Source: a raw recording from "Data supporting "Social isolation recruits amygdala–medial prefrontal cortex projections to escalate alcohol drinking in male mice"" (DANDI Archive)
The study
The authors image neurons of the basolateral amygdala (BLA) or medial prefrontal cortex in male mice, before or during social isolation, in drinking and social tasks. They ask how isolation and the amygdala-prefrontal pathway affect alcohol drinking and neural responses to alcohol and social contact.

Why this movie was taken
It is one of many recordings, not chosen for what it shows, and may be uneventful. Freely moving male mouse Cohort16-M2-2, before isolation, in a session of 15% alcohol versus water; trial 25 of 30, both bottles offered. BLA, one-photon head-mounted miniscope through a GRIN lens; GCaMP7f brightens when a neuron is active. Left: background-filtered fluorescence, fixed contrast. Right: each pixel minus its 25th percentile in this clip (a difference, not dF/F; black is below baseline). The stored 8-bit movie looks spatially band-pass filtered. No motion or bleaching correction was added. 200 frames, 3 raw frames averaged in each, about 0.3 s apart, 0 to 59.7 s. Cue light at 9.8 s signals about a minute of access. Water licks: 13.1, 22.8, 25.8-25.9 (two) and 57.0 s; no alcohol licks recorded. The animal is not visible; scale not recorded.

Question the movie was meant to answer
Does the activity of BLA neurons change around the cue or the licks, and if so in which cells and when?

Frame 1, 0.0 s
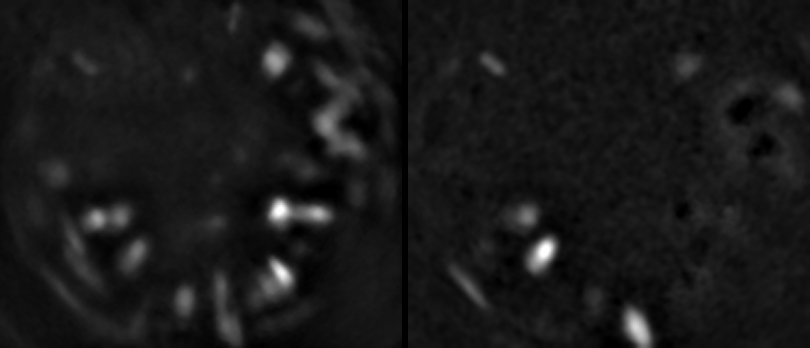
The basolateral amygdala is made up mostly of glutamatergic principal neurons, held in check by local GABAergic interneurons. From other work, it links cues and tastes to their value and sends that information to targets including prefrontal cortex and striatum; in mice learning a cue-reward task, bulk activity of its principal cells followed reward retrieval and moved to the cue [PMC7529459]. When a neuron here fires, calcium enters through voltage-gated channels, binds GCaMP7f and brightens the cell within a fraction of a second. The signal fades more slowly. The indicator itself can halve in about 0.3 s after a brief response [PMC10060165], but a burst can leave a cell bright for many seconds, so onsets date firing better than brightness does. The cue and water licks will test whether particular cells are recruited by the offer or by drinking.

Nearly ten seconds before the cue, the population is already active, but sparsely. One oval neuron among the lower-left cells and another at the lower edge of the field stand well above their own low levels, so both have probably fired recently. A neighbour of the first is modestly raised, as are a few fainter cells near the rim. The bright pair right of centre barely exceeds baseline, which suggests steady resting fluorescence rather than a current event. Two dark patches in the right-hand cluster are below their usual level, either from lower calcium or from slight tissue displacement or filtering. This activity cannot be a response to the cue or to a lick in this trial.

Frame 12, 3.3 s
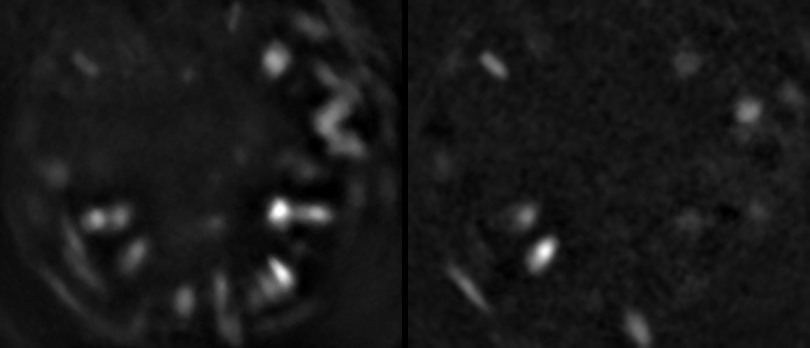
A neuron in the right-hand cluster has switched from quiet to active. Until 2.4 s it sat below its usual calcium level, by 2.7 s it was back near baseline, and by 3.3 s it was clearly above it. A rise of about a second, confined to one cell-sized spot while its neighbours hold their positions, fits renewed spiking. It also makes low calcium a likelier reason for that cell's earlier darkness than tissue displacement. The dark patch beside it, a separate neighbour, had mostly recovered by 0.6 s but did not go on to brighten.

Two left-side neurons also fire small bouts. The slender cell at the lower-left rim climbs between 0.3 and 0.9 s, and the rod-shaped upper-left neuron rises between 1.5 and 2.1 s; both then start to fade.

The lower-edge patch fades smoothly over the three seconds, as calcium clears after a burst that ended before the clip or tapers off. The oval lower-left neuron loses only about a tenth of its signal, which could mean continued firing or simply slow clearance. The cells thus change at different times, giving a measure of spontaneous turnover before the cue.

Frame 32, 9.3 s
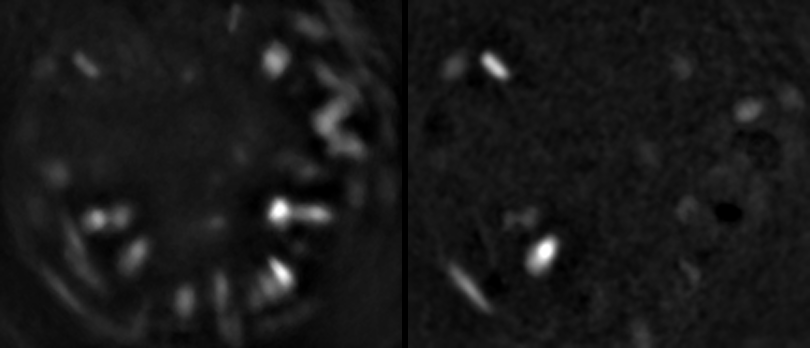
Several neurons on the left side of the field fire in fresh bouts just before the cue, while others wind down. The slender cell at the lower-left rim, dimming until 5.4 s, jumps by 6.3 s. The rod-shaped upper-left neuron fades until 6.0 s, then triples its signal above baseline by 7.2 s. The oval lower-left neuron, after sagging to 6.6 s, climbs to a new peak by 7.8 s. These rises of about a second followed by slower declines fit new spiking and then calcium clearance. The oval cell therefore fires in repeated bursts rather than continuously. The slender cell led the rod-shaped one in their earlier bouts too.

Meanwhile the lower-edge patch falls almost to baseline and the right-hand cluster cell fades gradually. The outer member of the bright pair is darkest by 9.0 s, after flickering up briefly near 3.9 and 6.0 s, which may be small bouts or slight movement.

The onsets fall within about a second, slender first, then rod-shaped, then oval. They are too staggered for one synchronous volley, but shared input or an arousal change remains possible. All precede the cue, so high signal in these cells just after it would not by itself be a cue response.

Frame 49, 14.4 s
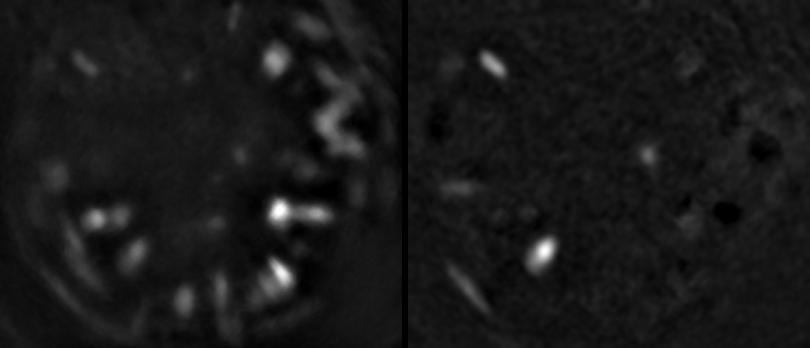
A small neuron in the sparse centre of the field starts firing just before the cue, so it is not a simple cue responder. It is flat until 9.0 s, faintly raised at 9.3 s and already past half its peak at 9.6 s, whereas the cue comes at 9.8 s. It peaks at 10.2 s and then fades over several seconds, as expected for a burst followed by calcium clearance. If the clocks agree, this firing is spontaneous, anticipatory or tied to unseen behaviour.

One cell does rise soon after the cue. The outer member of the bright pair goes from dark to modestly above baseline between 10.5 and 10.8 s and is dark again by about 13 s. The change has the cell's own outline, without a bright-dark edge, so a brief bout is likely. It made similar small rises at least twice before the cue, so this one is weak evidence of a response.

About one second after the 13.1 s lick, a short, elongated cell or process near the left rim appears between 13.8 and 14.4 s. Its compact shape, with no dark partner, fits firing, making it the candidate for that lick. The rod-shaped neuron's decline is interrupted by a small step at 13.5 s. The oval, slender and right-hand cluster cells keep fading, so there is no population-wide recruitment.

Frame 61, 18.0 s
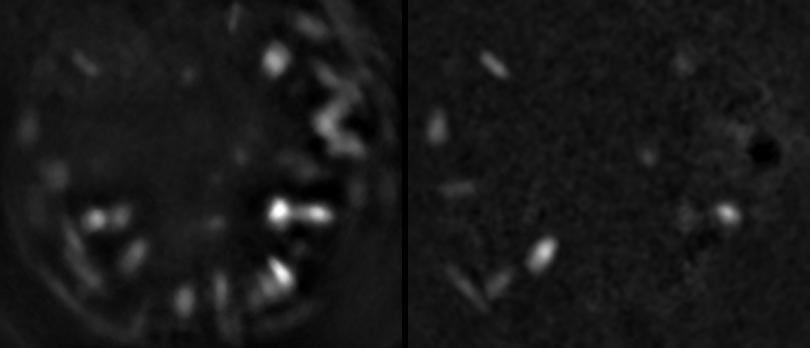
Three cells begin to fire almost together near 15.3 s, and the outer member of the bright pair then fires strongly at the end of this interval. A neuron at the left rim goes from below baseline at 15.0 s to a peak at 16.5 s. A smaller oblique cell beside the slender one emerges over the same second and steps up again by 17.4 s. The outer member makes a brief small rise at 15.3 s, fades by about 17 s, then brightens sharply at 18.0 s. Its inner partner holds position and rises only slightly, so a spike burst explains this step better than movement.

Each new signal keeps its own cell outline without bright-dark edges, so firing explains the joint start better than a tissue shift. Shared input is plausible. The elongated cell near the left rim, lit since 14.4 s, dims and recovers slightly near 17.7 s.

These onsets trail the 13.1 s lick by about two and nearly five seconds, too late for a simple lick-locked response, though delayed or unseen behavioural drive remains possible. Meanwhile the rod-shaped, slender and central cells fade, the last still consistent with one burst near the cue.

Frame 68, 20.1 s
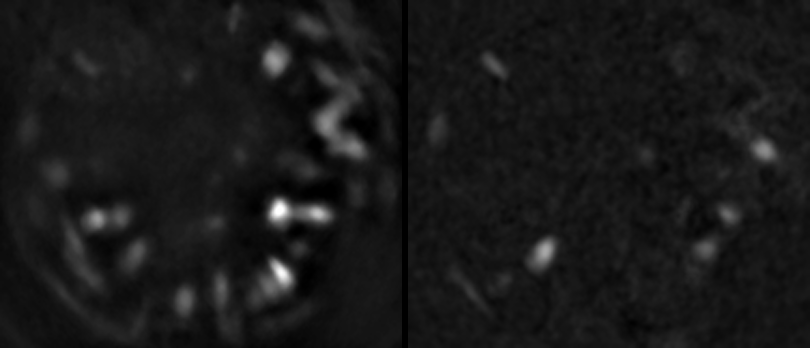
Two neurons on the right side of the field start firing almost together, about ten seconds after the cue and between licks. One, in the right-hand cluster, stays well below its usual calcium level through 19.2 s, reaches baseline by 19.5 s, and is clearly above it at 19.8 s and brighter still at 20.1 s. It is not the cluster cell that switched on near 3 s but the dark neighbour that then stayed quiet; the earlier cell is near baseline here. The other newcomer, a normally dim cell just below the bright pair, emerges at 19.8 s and strengthens. Neighbouring cells hold their positions, so spiking explains both rises better than displacement. Shared input is possible, but two cells could also coincide by chance.

The outer member of the bright pair peaks near 18.3 s and fades over the next two seconds, as expected after a short burst. The left-side cells recruited earlier also wane, and the oval neuron continues its slow decline.

The new onsets come nearly seven seconds after the last lick and about three before the next. Approach to the spout could drive them, but the animal is unseen.

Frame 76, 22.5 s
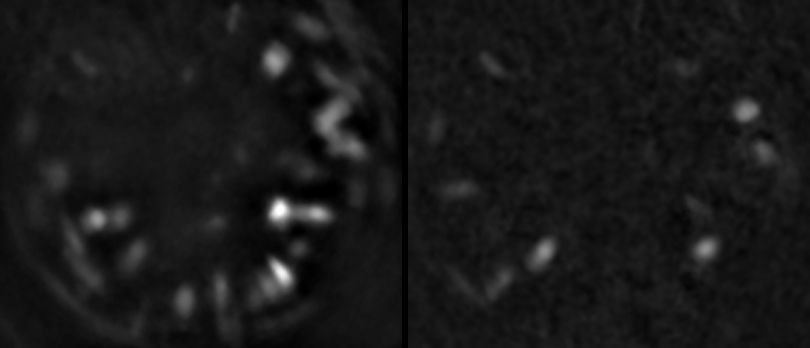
The cluster neuron that fired near 3 s joins the two right-side cells that had just started, so three cells there are recruited within about a second. It lies next to the first active cell in the right-hand cluster, is barely detectable at 20.1 s, clear at 20.4 s and at its peak by 21.0 s, then slowly declines. The cell below the bright pair also peaks near 21.0 s, while the first cluster cell is already fading. This close succession strengthens the case for shared input, though the staggered peaks show that the cells do not fire as one unit. A flickering bright-dark edge at the bright pair suggests slight movement, but the newcomer stays bright when that edge disappears, so spiking better explains its rise.

The small oblique cell beside the slender one brightens again by 22.2 s, and the elongated cell near the left rim strengthens by 22.5 s. All these onsets precede the 22.8 s lick, so they cannot be responses to it; preparation or approach remains a guess. The outer member of the bright pair returns nearly to baseline.

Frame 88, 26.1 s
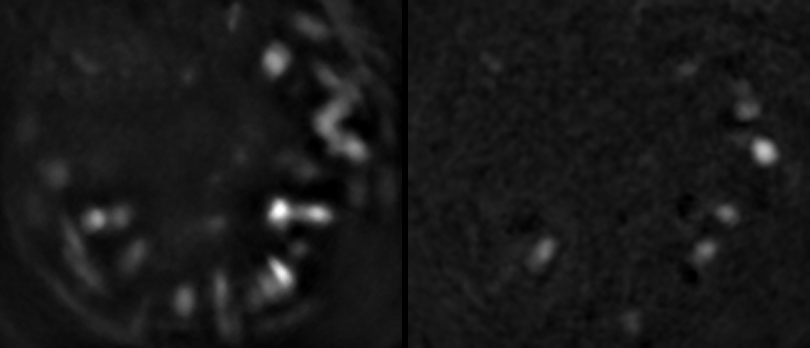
The first cluster cell to fire near 20 s, still raised before the 22.8 s lick, fires a second and stronger bout just after it. Its fading signal turns upward by 23.1 s, is far brighter by 23.7 s, peaks at 24.0–24.3 s and fades only a little by 26.1 s, as calcium clears slowly or some firing continues. Its cluster neighbour and the cell below the bright pair keep dimming, so this is selective to one cell. A rise within about 0.3 s makes it a candidate lick responder, but its earlier activity and the lack of any rise after the 13.1 s lick leave ongoing spontaneous or approach-related firing equally possible.

The outer member of the bright pair rises from dark at 25.2 s, is above baseline by 25.5 s and continues to climb through the two licks at 25.8–25.9 s. Its firing therefore starts before they do, and the change keeps the cell's outline. A lower-edge cell, the one farther from the rim of two that overlap there, lights by 25.2–25.5 s, also before those licks, then weakens. The left-rim and oblique cells fade away, while the oval neuron declines slowly, so drinking again brings no population-wide recruitment.

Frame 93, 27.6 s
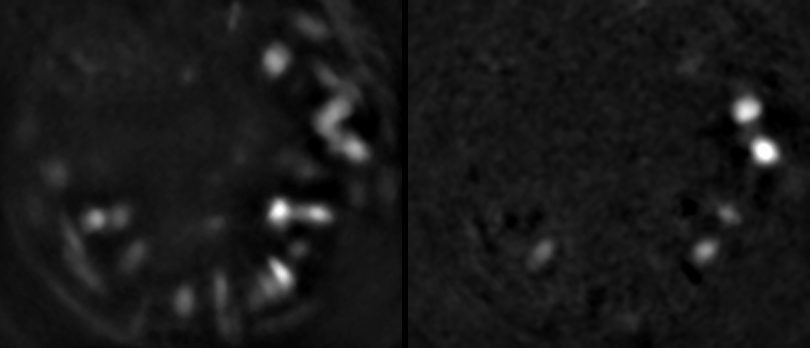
Two neighbouring neurons in the right-hand cluster start a new bout of firing almost together, just over a second after the paired licks at 25.8–25.9 s. The cell that fired near 3 and 21 s stays modestly raised through 26.7 s, then climbs by 27.0 s and is far brighter by 27.6 s. The neuron that burst after the 22.8 s lick holds its signal until 27.0 s, then rises again by 27.3 s. The cell below the bright pair also begins to brighten at 27.6 s. Each keeps its shape and position, so new spiking on top of calcium left from earlier bouts explains this better than movement.

These are the same three cells that fired within a second of each other near 20 s, but in a different order. Shared input is plausible, possibly from drinking or its aftermath, though the earlier joint bout had no lick. For the neuron that burst at 23 s, a rise now follows two drinking episodes, strengthening its candidacy, but the 13.1 s lick evoked none and its delays differ, about 0.3 s and well over a second.

The outer member of the bright pair peaks near 26.4 s and then fades, supporting a brief burst around the licks. The oval neuron continues to dim, so recruitment stays local.

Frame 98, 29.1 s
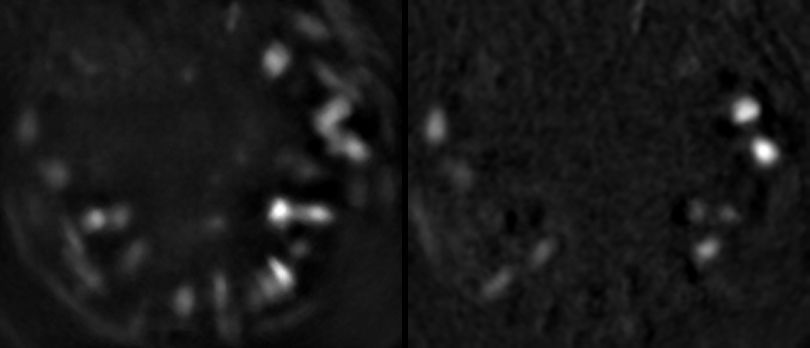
Two left-side neurons resume firing together about 2.3 s after the paired licks, while the right-hand pair remains bright. One is the left-rim neuron, absent at 27.9 s, faint at 28.2 s and climbing steadily to 29.1 s, which suggests several spikes over a second. The other is the small oblique cell beside the slender one, which also appears at 28.2 s but soon levels off, as expected of a smaller bout. These two also started together near 15.3 s, which hints at shared input but shows that they do not need a lick just before. The rod-shaped and slender cells that fired before the cue take no part.

All three right-side cells peak near 27.9 s and begin to decline, so the onsets on the two sides of the field follow each other within about a second. This is the densest cluster of onsets so far. A second cell near the left rim, rounder than the elongated one active earlier, starts to brighten at 29.1 s.

The oval neuron continues its slow fade. Faint rim streaks and a change in the bright pair at 28.8–29.1 s suggest slight movement, but the left-side rises began earlier and persist at fixed positions.

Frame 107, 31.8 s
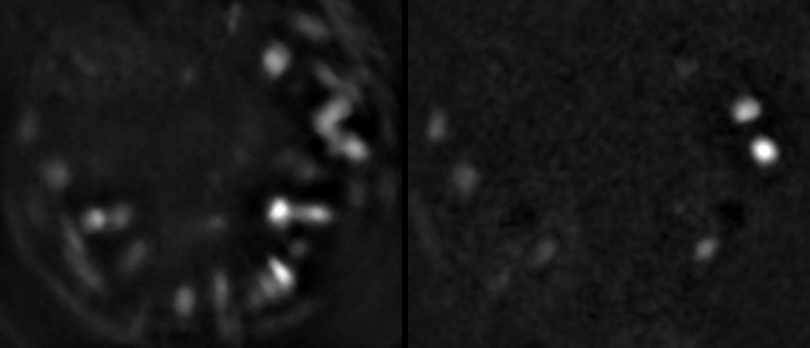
One neuron of the right-hand pair fires again while the bout that began on the left winds down. Its signal sags until about 30.6 s, then steps up by 31.2 s, more than five seconds after the paired licks. Slow clearance alone cannot produce such an increase, so it has kept spiking, in bursts. Its neighbour dims smoothly, which calcium clearance can explain without further firing. They may have been started by shared input, but they do not continue together.

The left-rim neuron dims from 29.1 s, so its climb was a short bout, and the small oblique cell also fades steadily. The oval neuron and the cell below the bright pair decline too. The rounder cell near the left rim rises sharply from baseline between 28.8 and 29.7 s, then fades by about a third by 31.8 s. Its isolated spot and smooth decay fit a single burst, one of the last onsets of the cluster that followed the licks, about three seconds after them. The patches at the bright pair vanish by about 30.6 s, supporting movement there. With no cue or lick in this interval, the sustained firing cannot be assigned to drinking.

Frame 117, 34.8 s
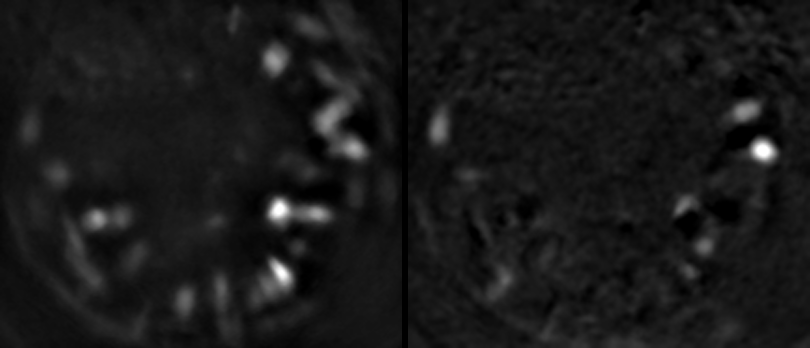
One neuron in the right-hand pair fires yet another bout, while most other active cells wind down with no lick or cue to explain it. Its signal declines slightly until 33.0 s, steps up by 33.3 s and then fades a little, more than seven seconds after the paired licks. A second upward step settles the question of slow clearance versus repeated spiking in favour of spiking. Its neighbour fades gradually, as do the cell below the bright pair, the oval neuron and the rounder left-rim cell. The outer member of the bright pair stays below its usual level, so it is probably quiet.

The left-rim neuron and the small oblique cell start a new bout together, the oblique cell rising by 34.2 s and the rim neuron by 34.5 s. At 34.8 s bright-dark edges are strong across the whole field, including beside the right-hand and bright pairs, which points to tissue displacement. The two rises begin at or before the shift's onset, sit exactly where those cells fired before and show no dark partner, so firing is the better explanation. The new patch at the inner member of the bright pair cannot be called firing. The animal may have moved, but it is unseen.

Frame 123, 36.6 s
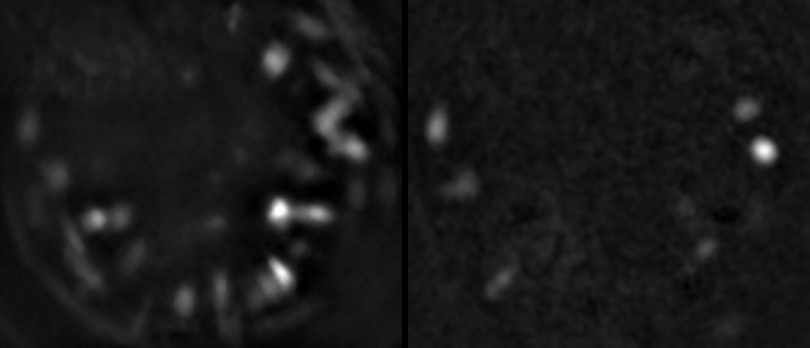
The left-rim neuron really is firing: it peaks near 35.4 s and stays clearly raised at 36.6 s, after the bright-dark edges seen across the field have gone. Its companion, the oblique cell beside the slender one, peaks at the same time and also remains raised, so the two have again fired together. The edges persist through 35.7 s and mostly fade by 36.3 s, as if the tissue shifted for about a second and then settled. The patch at the inner member of the bright pair fades with them, so it was displacement rather than spiking.

A patch near the left rim strengthens by 35.4 s and holds through 36.6 s. Its irregular outline is two cells: the rounder one, still fading from its burst near 29.7 s, and the elongated one beside it, active earlier near 14 and 22 s, which supplies the new rise. Because it outlasts the shift, renewed firing is likely.

In the right-hand pair, the brighter neuron declines only slowly more than ten seconds after the paired licks, while its partner keeps dimming. With no cue or lick here, the left-side activity may accompany the animal's unseen movement, or be spontaneous.

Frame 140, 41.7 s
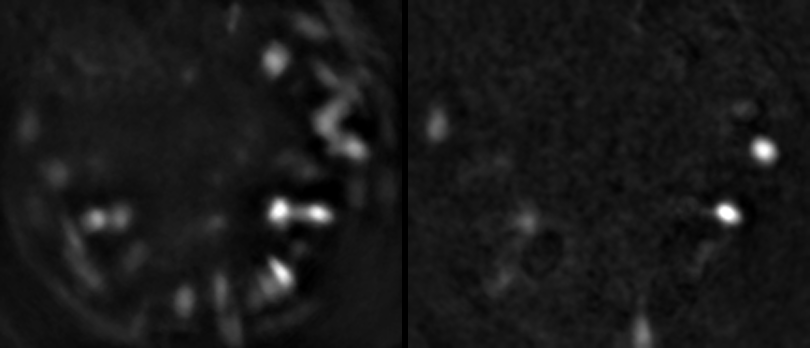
The outer member of the bright pair fires in two bouts, although there is no cue or lick in this interval. It rises in steps from its usual level at 36.9 s to a first peak near 38.4 s, declines through 40.8 s, then jumps well above that peak by 41.7 s. The cell keeps its shape and position, so renewed spiking on residual calcium fits. Having now fired several times well away from drinking, it is a weaker candidate for a lick responder.

The brighter right-hand neuron fires again too, stepping up between 36.9 and 37.5 s, eleven seconds after the paired licks, and is only beginning to sag by 41.7 s. Its partner nears baseline. The left-rim and oblique cells start another joint bout between 38.1 and 39.0 s, then fade; such repeated pairing is unlikely to be chance and suggests common input or coupling.

Between 41.1 and 41.7 s, three cells far apart light together: the outer member of the bright pair, the inner member of the lower-left pair, and a lower-edge cell. The last lies closer to the rim than the one that fired near 25.5 s and overlaps it. Shared input could explain this near-coincidence. The patch made by the two cells behind the left rim fades, slowly, over the interval.

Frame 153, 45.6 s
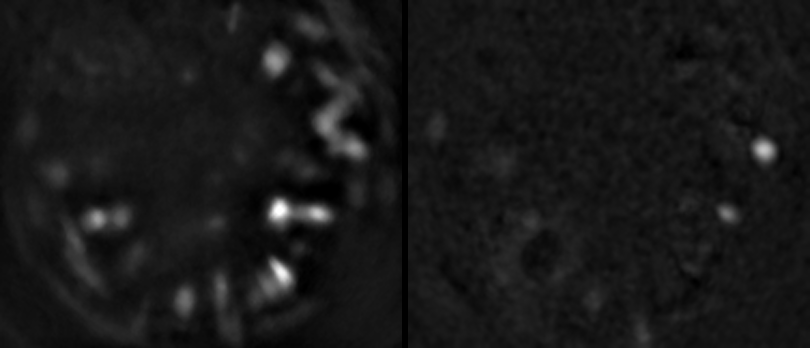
The active neurons now wind down together, with calcium clearing faster than new spikes replenish it. The outer member of the bright pair fades smoothly from about 42 s, losing about two-thirds of its signal above baseline by 45.6 s while keeping its shape and position, as expected after a burst. The lower-edge neuron and the inner lower-left cell fade too. Their gradual decay supports a real bout near 41.7 s rather than a one-frame shift.

The long-active right-hand neuron also dims, losing less than a third over the same four seconds. Its decay is now smooth, without the upward steps of the earlier bouts, so it has probably stopped firing strongly and is clearing calcium slowly. Cells evidently differ several-fold in how fast their signal decays, so brightness alone is a poor guide to whether a neuron is still spiking.

The left-rim neuron sinks toward baseline. The oval lower-left neuron has come down to its own low level after a long, smooth decline, so it is quiet.

Only a faint patch between the rod-shaped and lower-left cells brightens, appearing at 41.7 s and stepping up at 43.8 s, then weakens. With no cue or lick, this looks like spontaneous turnover, though unseen behaviour could contribute.

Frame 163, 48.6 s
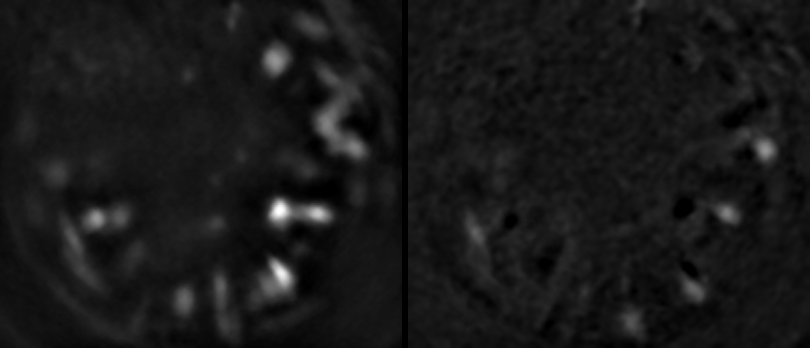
Three cells on the left and lower sides start firing within about a second, against continued winding down of the earlier bouts. An elongated cell just above the slender one, and distinct from it, climbs from 46.8 to 47.7 s. The lower-edge cell last seen near 25.5 s lights by 47.4 s, and a normally bright cell at the lower right, below the bright pair, jumps by 47.7 s and peaks at 48.0 s. Each rise fills the cell's own outline, persists to the end of the interval and begins to decay, as expected for calcium after a burst. The close timing suggests shared input.

The tissue also shifts slightly, mainly around 48.0–48.6 s, giving dark patches beside the inner member of the bright pair and in the right-hand cluster. That shift is far too small to create the three rises, though it may distort their edges. The outer member of the bright pair falls nearly to baseline by 48.0 s and rebounds by 48.6 s at its usual place, probably a small new bout.

The long-active right-hand neuron keeps losing signal slowly. No cue or lick falls here; an unseen body movement is a plausible cause of the shift and perhaps of the firing.

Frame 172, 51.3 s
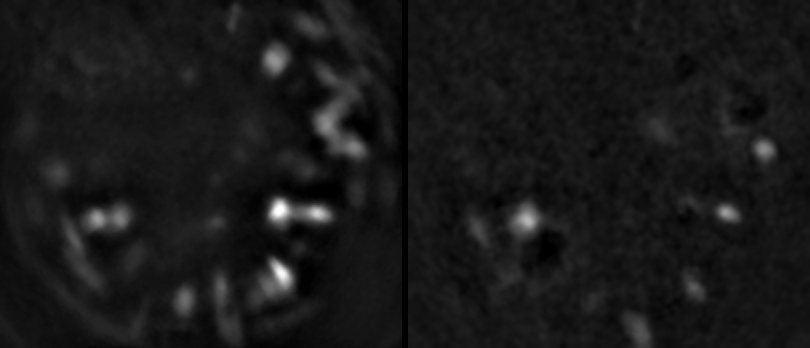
The inner member of the bright lower-left pair starts a new bout of firing: it is quiet at 50.4 s, clearly raised by 51.0 s and brighter still at 51.3 s. It stays in place and the bright-dark edges across the field have largely gone by 49.5 s, so spiking explains this rise better than displacement. The lower-edge cell nearest the rim brightens in the same last frame, and these two also fired together at 41.7 s. The oval neuron beside the bursting cell is quiet. Its apparent darkening at 51.0–51.3 s coincides with the neighbour's jump and is better explained by a filtering halo than by inhibition.

The outer member of the bright pair dims by 49.2 s, then rises sharply between 49.5 and 49.8 s to well above its earlier rebound, which fits renewed firing. The elongated cell near the slender one, the other lower-edge cell and the bright cell at the lower right outlast the shift and wane slowly, as after real bouts. A dim cell between the sparse centre and the right-hand cluster begins to emerge from 50.4 s.

The long-active right-hand neuron remains raised. These onsets come about 24–25 s after the last lick and nearly six before the next, so they look spontaneous or driven by unseen behaviour.

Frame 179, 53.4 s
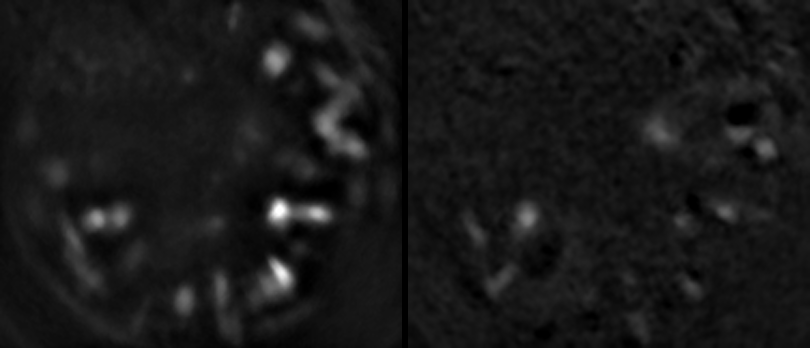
A dim neuron between the sparse centre and the right-hand cluster gradually becomes more active while most other bouts wind down. It is faint at 51.3 s and strengthens until about 52.8 s, then holds. Such a slow climb suggests repeated spiking rather than one burst, and its soft outline probably means it lies out of focus. The small oblique cell beside the slender one fires again as well, rising by 51.6 s and staying raised through 53.4 s. It lies exactly where it fired in earlier bouts, so displacement is unlikely, but this time its usual companion, the left-rim neuron, stays near baseline. Their coupling is therefore not obligatory.

The inner lower-left neuron fades from its 51.3 s peak, consistent with a brief bout. The dark patch beside it lightens slightly as it dims, which supports a filtering halo for part of that darkening. The outer member of the bright pair, the long-active right-hand neuron and the lower-edge cells also decline.

By 53.4 s, sharper bright-dark edges around the right-hand cluster and bright pair indicate tissue movement, so the new patch there is not clear firing. All this precedes the 57.0 s lick by over three seconds.

